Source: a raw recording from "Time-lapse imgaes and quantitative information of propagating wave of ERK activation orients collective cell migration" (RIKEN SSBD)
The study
The authors film MDCK (dog kidney epithelial) cells to study how ERK activity relates to collective migration. The collection includes FRET biosensor recordings of ERK activity, co-imaging with myosin light chain, DMSO versus an ADAM10 inhibitor, and light-driven ERK activation.

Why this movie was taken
It belongs to the light-driven set, and is inferred to be the experiment in which a zone of activating light is moved along the cells. Live cells in a horizontal strip express CRY2-CRaf and membrane-anchored CIBN-EGFP-KRasCT (blue light recruits CRaf to the membrane, activating the ERK pathway), plus FLAG-MEK-mCFP. Two grey panels show the same field at the same time. Top: mCherry-ERK, cytoplasmic (dark nucleus) when inactive, entering the nucleus when activated. Bottom: H2B-iRFP, marking nuclei. 20x objective, 0.74 µm per pixel (enlarged 2x), 156 frames, 2 min apart by the archive's listing, 0 to 310 min. The light is not shown; its timing, position and direction, and any drug, are not recorded. Cropped by the depositors; fixed contrast per panel, brightest cells clipped.

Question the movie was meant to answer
Where and when along the strip does mCherry-ERK enter or leave nuclei, and do the cells move in any consistent way in relation to it?

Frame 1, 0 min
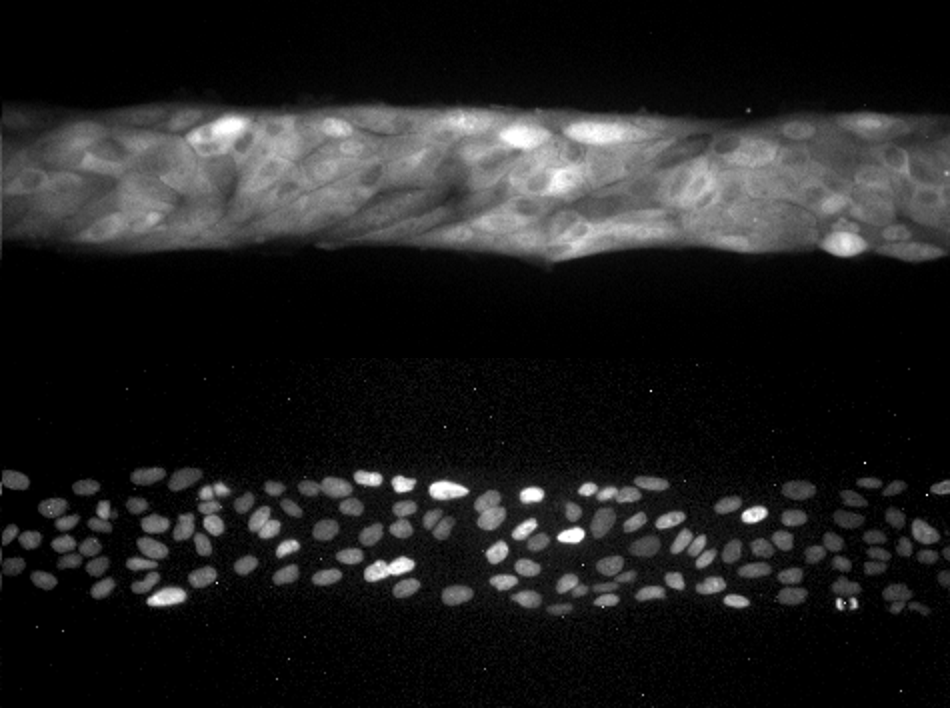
These MDCK cells form a confluent epithelial ribbon, about 100 µm across and several cells wide, held together by cell-cell junctions, with a free edge along each side. Each cell carries a light switch: blue light makes CRY2-CRaf bind membrane-anchored CIBN, and the recruited CRaf drives MEK, which phosphorylates ERK. MEK normally helps hold inactive ERK in the cytoplasm; phosphorylated ERK lets go and enters the nucleus, so mCherry-ERK position serves as the readout. In other work on MDCK sheets, ERK activity spreads from cell to cell as waves, and cells move against the wave direction, with ERK raising cell volume and mobility [PMC7892579]. A moving zone of activation would test whether imposed ERK activity is enough to steer cells.

At the start there is no bounded zone of activation. ERK looks partly active along the whole ribbon: in roughly 70% of cells the nucleus matches or outshines its surrounding cytoplasm, and only about 30% have clearly darker nuclei, though expression varies widely and thickness adds signal. Mid-ribbon cells are stretched obliquely, and the edges are mostly smooth, with one pointed protrusion. The tissue is still proliferating: near one end, at one edge, a rounded cell is in anaphase, its H2B-labelled chromosomes pulled into two plates.

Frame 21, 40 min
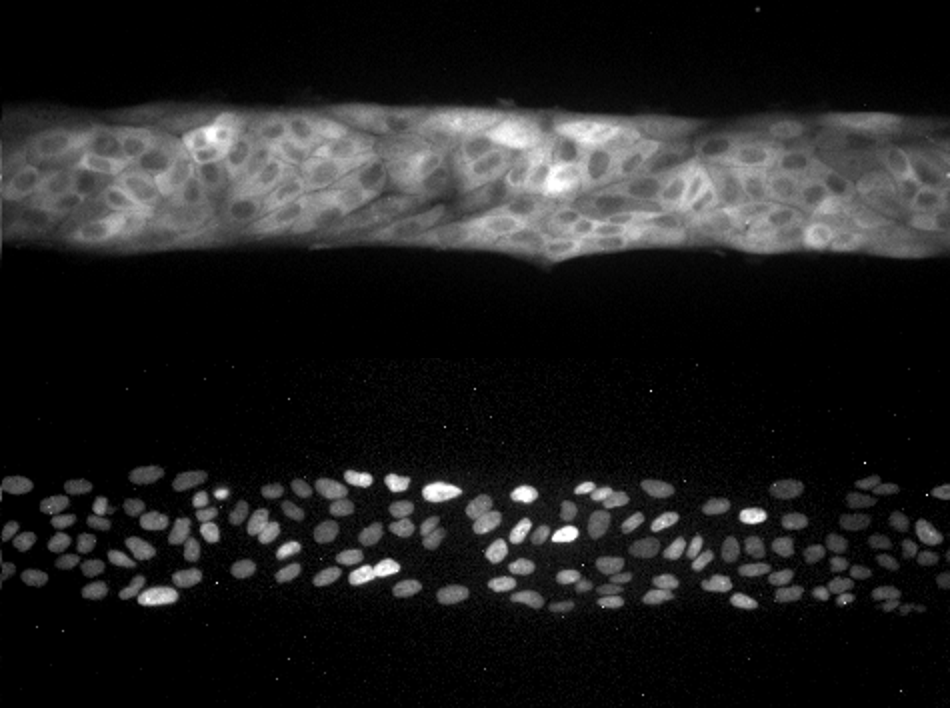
ERK is switching off along the whole ribbon: mCherry-ERK leaves the nuclei, so by about 20 min most interior cells show crisp dark nuclei, with only a little further loss by 40 min. A few cells near the upper edge still have nuclei as bright as their cytoplasm.

The loss is nearly simultaneous from end to end, with no travelling front, so it looks like shared relaxation from an earlier stimulus. Light during setup could have activated the pathway; in the dark CRY2 lets go of CIBN within minutes, and phosphatases then inactivate MEK and ERK. The light switch is not needed to explain it, however: in a ribbon of MDCK cells filmed for the same project without that switch, ERK also starts raised and falls within about 30 min. Handling or the change of medium is therefore at least as likely. An unrecorded inhibitor could look similar.

Nuclei mostly shift only a few micrometres, many in mid-ribbon one way but others the opposite way, so there is no ribbon-wide migration in this low-ERK state. The anaphase cell has divided, and its daughters have settled back into the epithelium.

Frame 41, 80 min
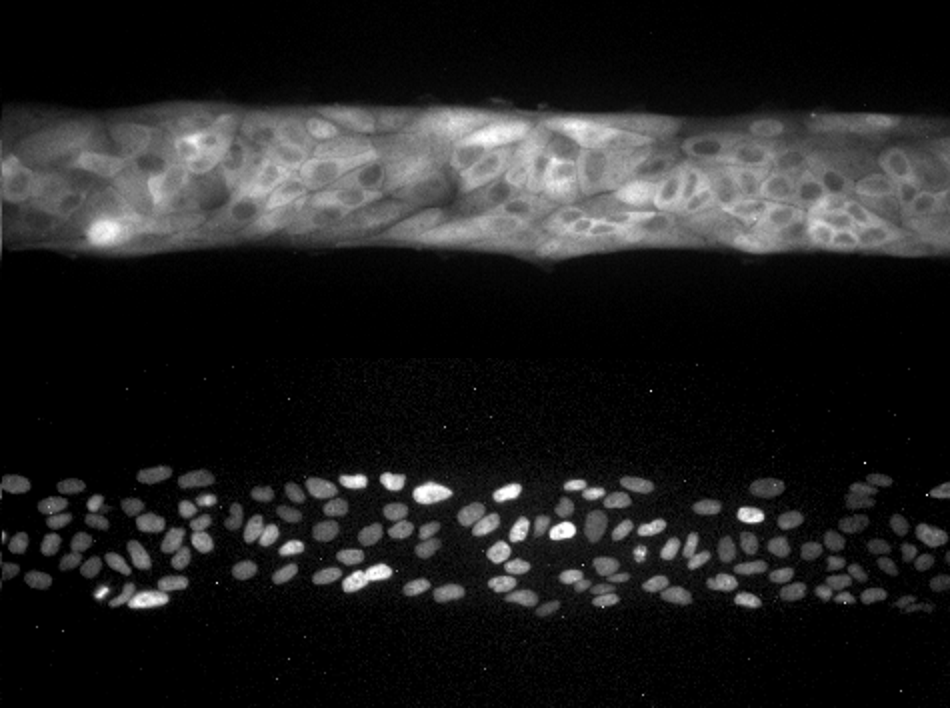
ERK is switching back on, partially and unevenly. Around 60 min most interior nuclei still excluded mCherry-ERK, but by 74 to 80 min many match their cytoplasm and a few outshine it, while the H2B nuclei stay sharp, so defocus does not explain the loss of contrast. Re-entry is largely confined to the half opposite the cell that divided at the start: there the share of clearly dark nuclei drops from about 60 to 40%, whereas in the other half most nuclei remain dark. Low-ERK cells persist beside active ones.

Light-recruited CRaf could have restarted MEK here, with expression differences making the response patchy, but spontaneous or neighbour-triggered pulses could look similar. One partial activation pattern does not establish a travelling zone.

Migration is still not coordinated across the ribbon: many upper-edge nuclei in the middle and less active half shift about 3–15 µm toward the more active half, interior nuclei follow by only 1–4 µm, and lower-edge nuclei go both ways. Two cells enter mitosis, one at the lower edge of the more active half with a metaphase-like plate and one in the interior with condensed chromosomes; their brightness reflects rounding and nuclear breakdown, not ERK activity.

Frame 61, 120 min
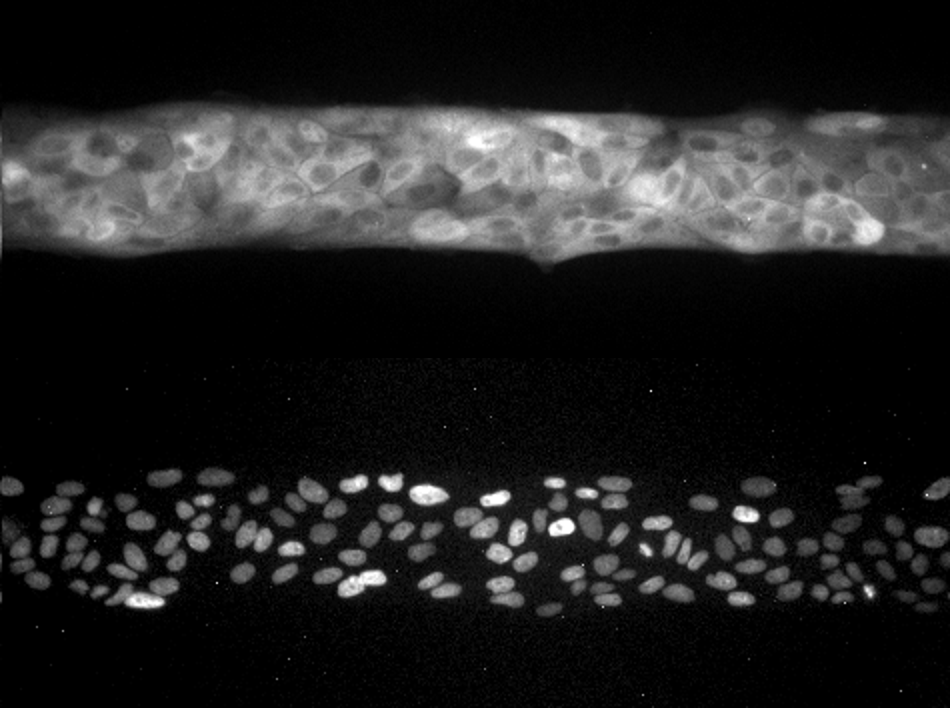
ERK activity stays a mosaic instead of organizing into a band. Cells with mCherry-ERK at similar levels in nucleus and cytoplasm still sit beside cells with dark nuclei. Exclusion is commoner in the half where the first cell divided, with about 70% of nuclei clearly dark, and by 120 min it creeps back in the other half too, to about 60%. If light is acting here, it has not imposed a clear moving zone; cell-to-cell variation in ERK pulses or in tool expression could maintain this patchiness.

Migration is also only local. Many upper-edge nuclei in the middle and less active half move another 2–9 µm toward the more active half, one of them about 15 µm, but two in the more active half move about 8 and 14 µm the other way, and many interior nuclei shift only 1–3 µm.

The edge cell enters anaphase by about 94 min and its daughters flatten back. The interior mitotic cell keeps a metaphase plate from 86 to 120 min while the plate tilts, so its spindle is rotating; the checkpoint probably still delays anaphase. A third cell, near the lower edge in the half of the first division, rounds from about 100 min, condenses its chromosomes and forms a plate by about 112 min.

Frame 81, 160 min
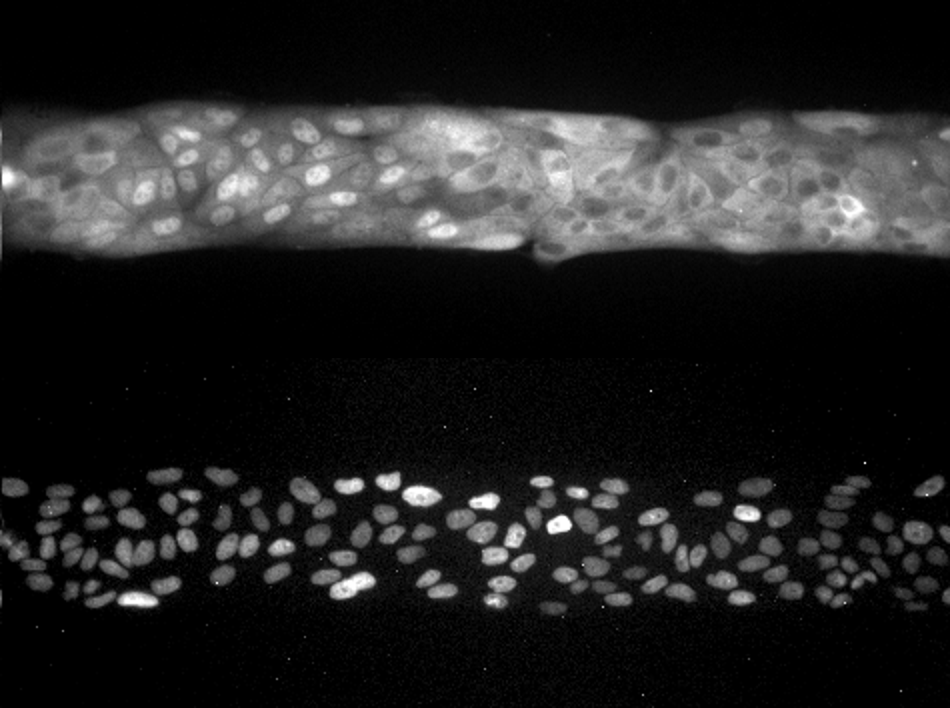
ERK switches on abruptly across a whole block of tissue. In the half opposite the first dividing cell, about 220 µm of ribbon takes mCherry-ERK into its nuclei almost together: most of these cells switch within about 4 min around 126 min, and both borders then stay nearly still until about 144 min. The block next shifts toward the other end, its front gaining roughly 60 µm and its rear roughly 40 µm by 160 min, so nuclei near the outer end dim again, while the half with the first dividing cell still mostly excludes ERK. So many cells starting at once, with no wave crossing the block, strongly fits light-recruited CRaf, followed by dephosphorylation after the light moves off; the light itself is unseen.

Migration becomes more consistent within the block: most nuclei shift about 4–8 µm, and some 13 µm, against its advance, whereas many in the far half move less and in mixed directions. This fits ERK-guided movement, although upper-edge nuclei were already drifting that way. Neighbouring nuclei close up near the block's outer border.

The interior metaphase cell separates its chromosomes at about 132 min. The lower-edge cell loses its rounded shape by 160 min, but its chromatin has become one curved, two-lobed mass without two clearly separate sets, so division or exit without it both remain possible.

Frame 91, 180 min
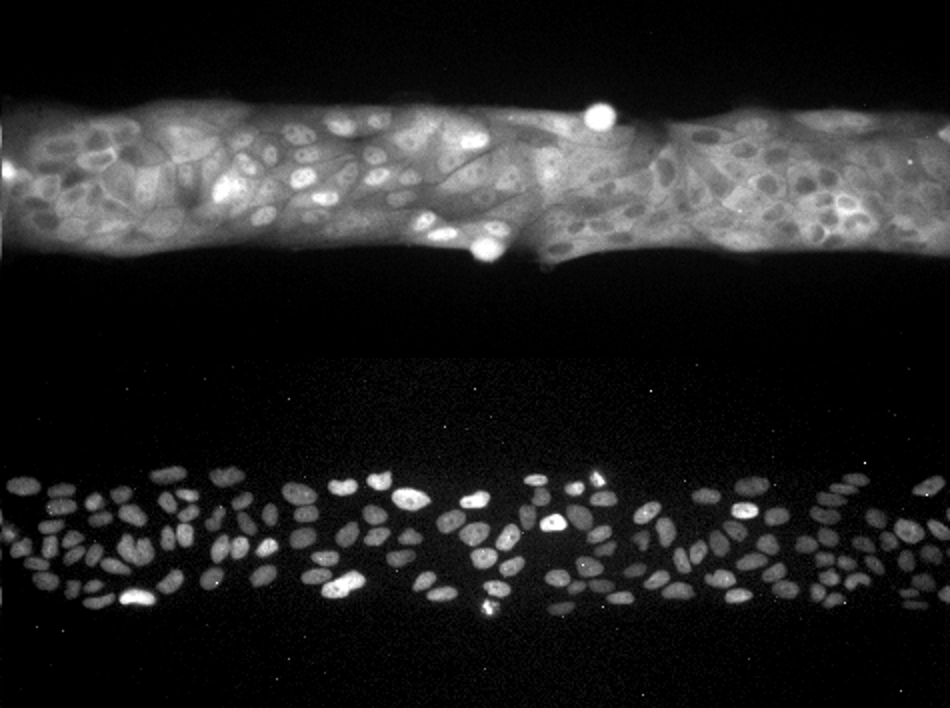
The ERK-activity zone keeps travelling as a bounded band, about 250 µm long. At its front, cells in mid-ribbon take mCherry-ERK into their nuclei; at its rear, nuclei that were bright at 160 min match or fall below their cytoplasm. Both borders move roughly 50 µm in 20 min, so the band translates rather than spreads. That strengthens the moving-light reading: CRaf probably activates MEK ahead while phosphatases erase the signal behind. A self-propagating wave explains the earlier switching-on of a whole block less well.

Movement follows this pattern. Most nuclei in the band shift about 3–9 µm against its advance, while most behind it move 1–5 µm the other way, so cells converge near the rear border. In other work ERK raises MDCK cell volume and mobility [PMC7892579], so cells may shrink and slow again as ERK falls. Nuclei just ahead also drift backward by about 2–5 µm, perhaps pulled through junctions.

Two edge cells round into bright balls, the lower from about 164 min and the upper from about 172. The upper one's chromatin condenses into a ring, as in prometaphase, so it is probably entering mitosis; the lower one's is a compact clump without a plate, so mitosis and death both remain possible. Their overall brightness is not ERK activation.

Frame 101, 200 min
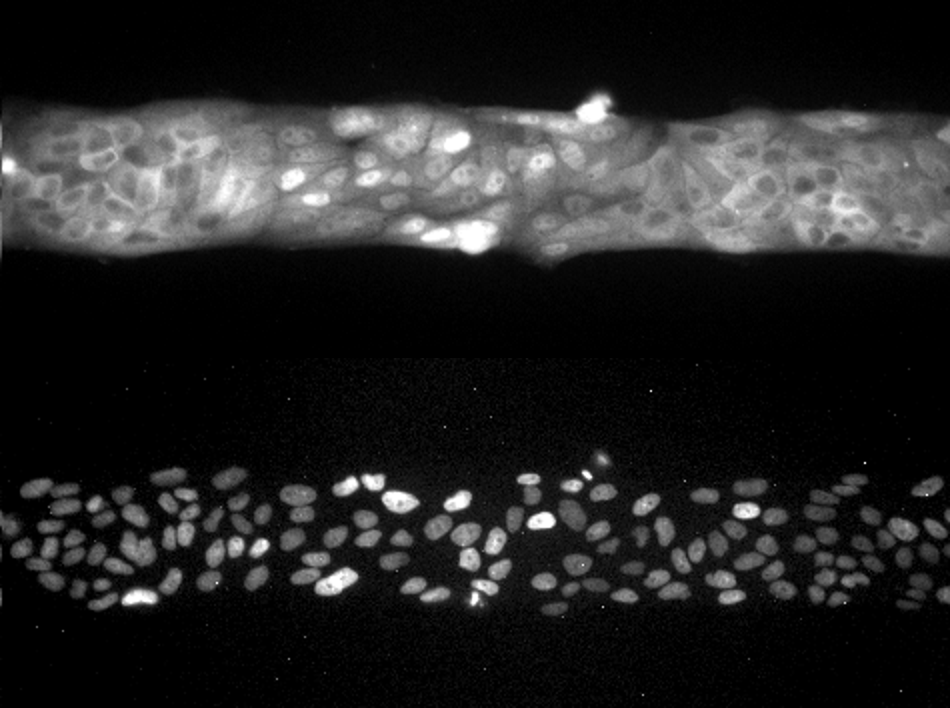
The ERK-activity band keeps translating at a similar pace: both borders move on by roughly 50–70 µm. At its front, a lower-edge cell shows the switch clearly: its nucleus excludes mCherry-ERK at 180 min, matches the cytoplasm by about 190 and outshines it by 194. That speed fits ERK release and nuclear import after upstream activation, probably by light-recruited CRaf. Behind the band, dark nuclei reappear as ERK is presumably dephosphorylated and exported.

The movement pattern strengthens. Most nuclei in the band, including newly activated ones at the front, shift about 3–9 µm against its advance, while nuclei well ahead move only about 1 µm. Near the outer end, several low-ERK nuclei move 1–4 µm the opposite way. Neighbouring nuclei therefore draw apart by about 10% at the front and close up slightly at the rear, so cells seem to spread as ERK rises and pack again as it falls. Recovering contractility could contribute, but is not visible here.

The upper ball is dividing: its chromosomes form a plate by 184 min and separate by 200. The lower one also forms a bar, making mitosis likelier there.

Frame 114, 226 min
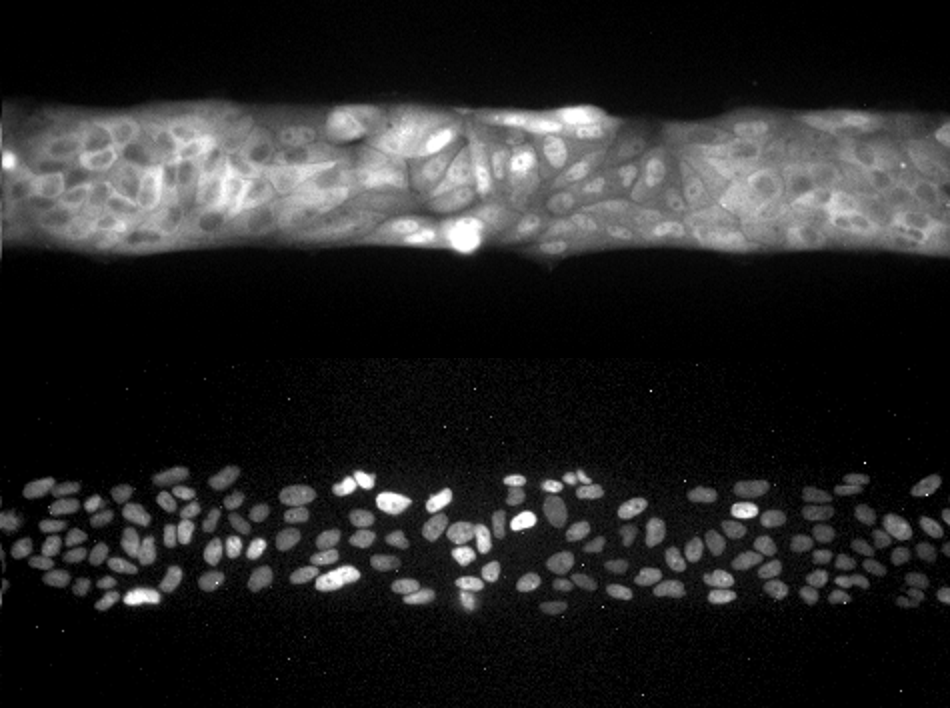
The ERK-activity band keeps translating: in 26 min cells take mCherry-ERK into their nuclei roughly 50–65 µm farther ahead, while nuclei at the old rear fade to match or fall below their cytoplasm. Both borders still advance steadily, which fits a moving imposed stimulus followed by dephosphorylation, though the light itself remains unseen.

Cells moving against the band are now recruited farther along. Most nuclei already within it shift about 6–12 µm, and newly activated ones near its front 4–8 µm; those beyond move only about 2 µm. Low-ERK cells just behind mostly stall, and those farther back creep 1–2 µm the opposite way, so displacement tracks the band. Neighbouring nuclei draw apart by about 8% at the front and close by about 5% at the rear. Cytoplasm in the band looks dimmer, partly because mCherry-ERK has moved into nuclei, and brightens again behind it; with the wider spacing, cells may flatten while ERK is high and thicken as it falls, but thickness is not measured.

The upper edge cell's daughters flatten back into the ribbon. The lower edge cell stays round with blurred, compact chromatin, so its fate is unresolved: delayed mitosis or death.

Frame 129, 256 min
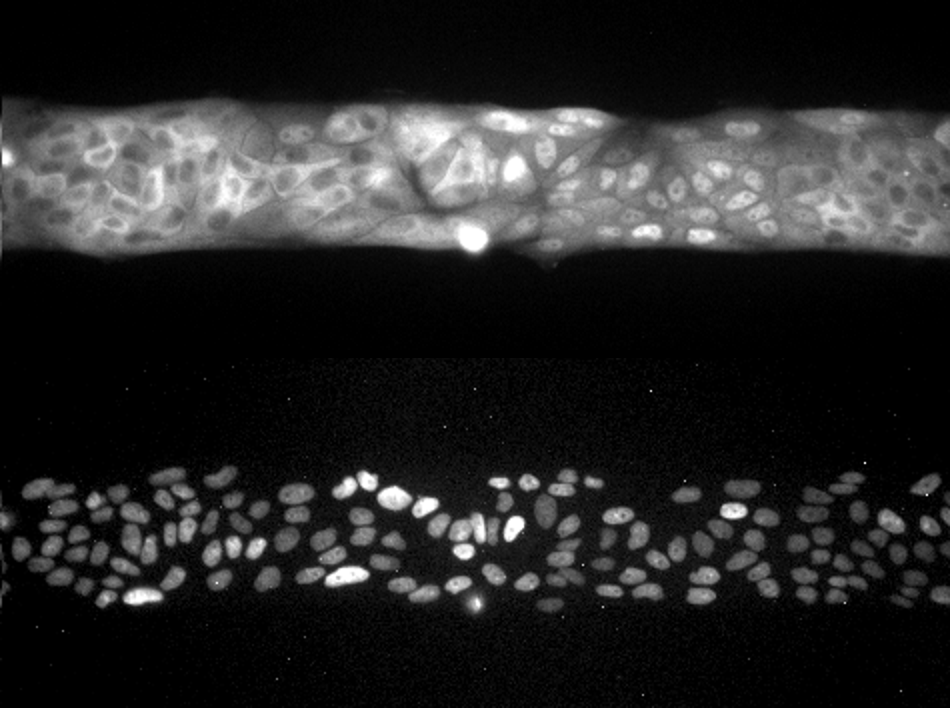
The ERK-activity band keeps travelling at its earlier pace. Cells ahead of the old front, whose nuclei matched or excluded mCherry-ERK at 226 min, gain bright nuclei by about 246 min. The front has advanced roughly 70 µm, and nuclei near the old rear lose their excess. A few strong expressers at the rear stay bright, so switch-off is less uniform.

Many nuclei in the band shift about 6–12 µm against its advance, including newly activated ones; those just ahead move about 2 µm, while low-ERK nuclei far behind mostly hold still, a few moving about 2 µm the opposite way. Between them cells pack together, and a dark cleft deepens between neighbours, probably a fold or compressed junction. Within the band, the upper edge stays dim and indented where nuclei are sparse, as if stretched and thinned, though thickness is unmeasured.

The lower edge cell has stayed round for about 90 min without anaphase, and its chromatin is now a small compact clump, so death looks likelier than delayed mitosis.

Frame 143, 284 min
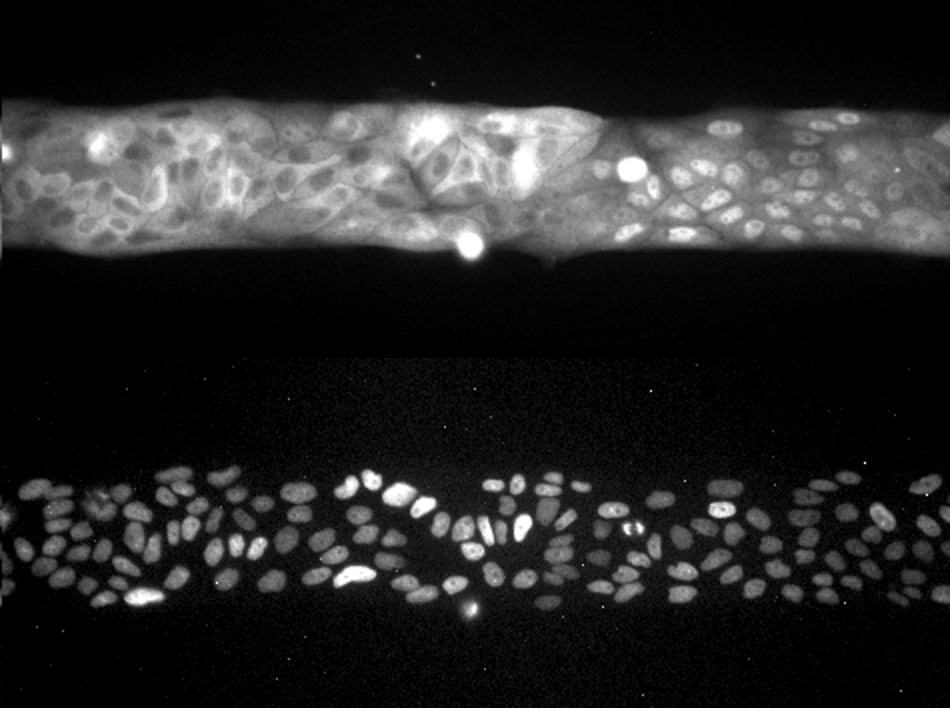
The ERK-activity band keeps moving toward the far end, where the first cell divided. Ahead of its old front, nuclei that excluded mCherry-ERK first match their cytoplasm, then outshine it, advancing the front roughly 75 µm in 28 min. At its rear, nuclei fade into or below their cytoplasm over a similar or slightly longer stretch, and several upper-edge nuclei lose their excess as their cytoplasm brightens, so switch-off follows with a delay. Light-recruited CRaf and subsequent dephosphorylation remain the likely cause.

Many cells within the band move 6–17 µm against its advance, the largest shifts so far; those newly activated at the front move about 4–10 µm, and most near the far end barely shift. Behind the rear, many nuclei move 2–4 µm the opposite way, so neighbours still converge there.

One cell in the band rounds by 266–270 min, aligns its chromosomes by 272–274 and separates them by 284; its brightness is not an ERK readout. In the first-activated half, another cell's chromatin breaks into several small bright pieces from about 260 min, without forming a plate, and its body then brightens and rounds: more like apoptosis than mitosis, though death is not directly marked. The compact lower-edge cell is unchanged.

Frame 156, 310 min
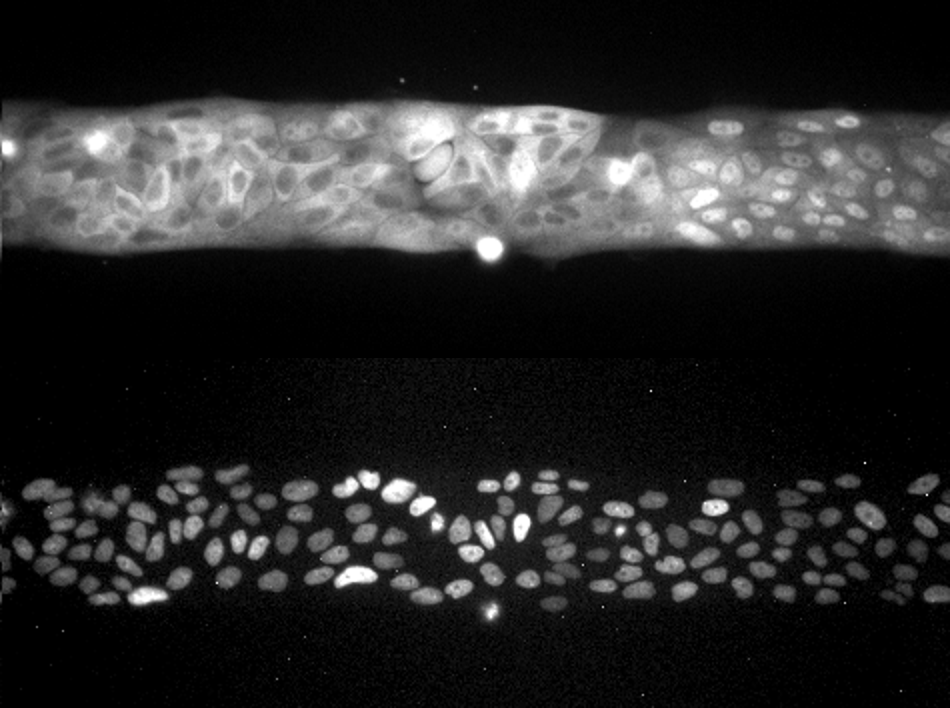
The ERK-activity band carries on toward the far end. Its rear advances roughly 60 µm; nuclei there lose mCherry-ERK, and cells farther back regain dark nuclei. Ahead, more cells gain bright nuclei, though the front is now too near the field's end to measure well.

Many nuclei in the band shift 3–10 µm against its advance, while many far behind move 1–4 µm the opposite way, so cells still converge near the rear. The movement keeps following the band, supporting ERK as a steering signal, probably set by light-recruited CRaf, although the light is unseen.

Beside the dark cleft, a cell suddenly rounds up between 306 and 310 min: mCherry-ERK fills its dark nucleus by 308, its chromatin shrinks to a small compact mass and a gap opens around its smooth body. This is probably death or extrusion under crowding, with mitotic rounding possible. The dividing cell pinches in two by 286–288 min; one daughter's chromatin relaxes as it flattens, while the other's is still compact. The cell with broken-up chromatin in the first-activated half still forms no plate, which favours death. The round lower-edge cell slides about 15 µm toward the band, its chromatin still compact.

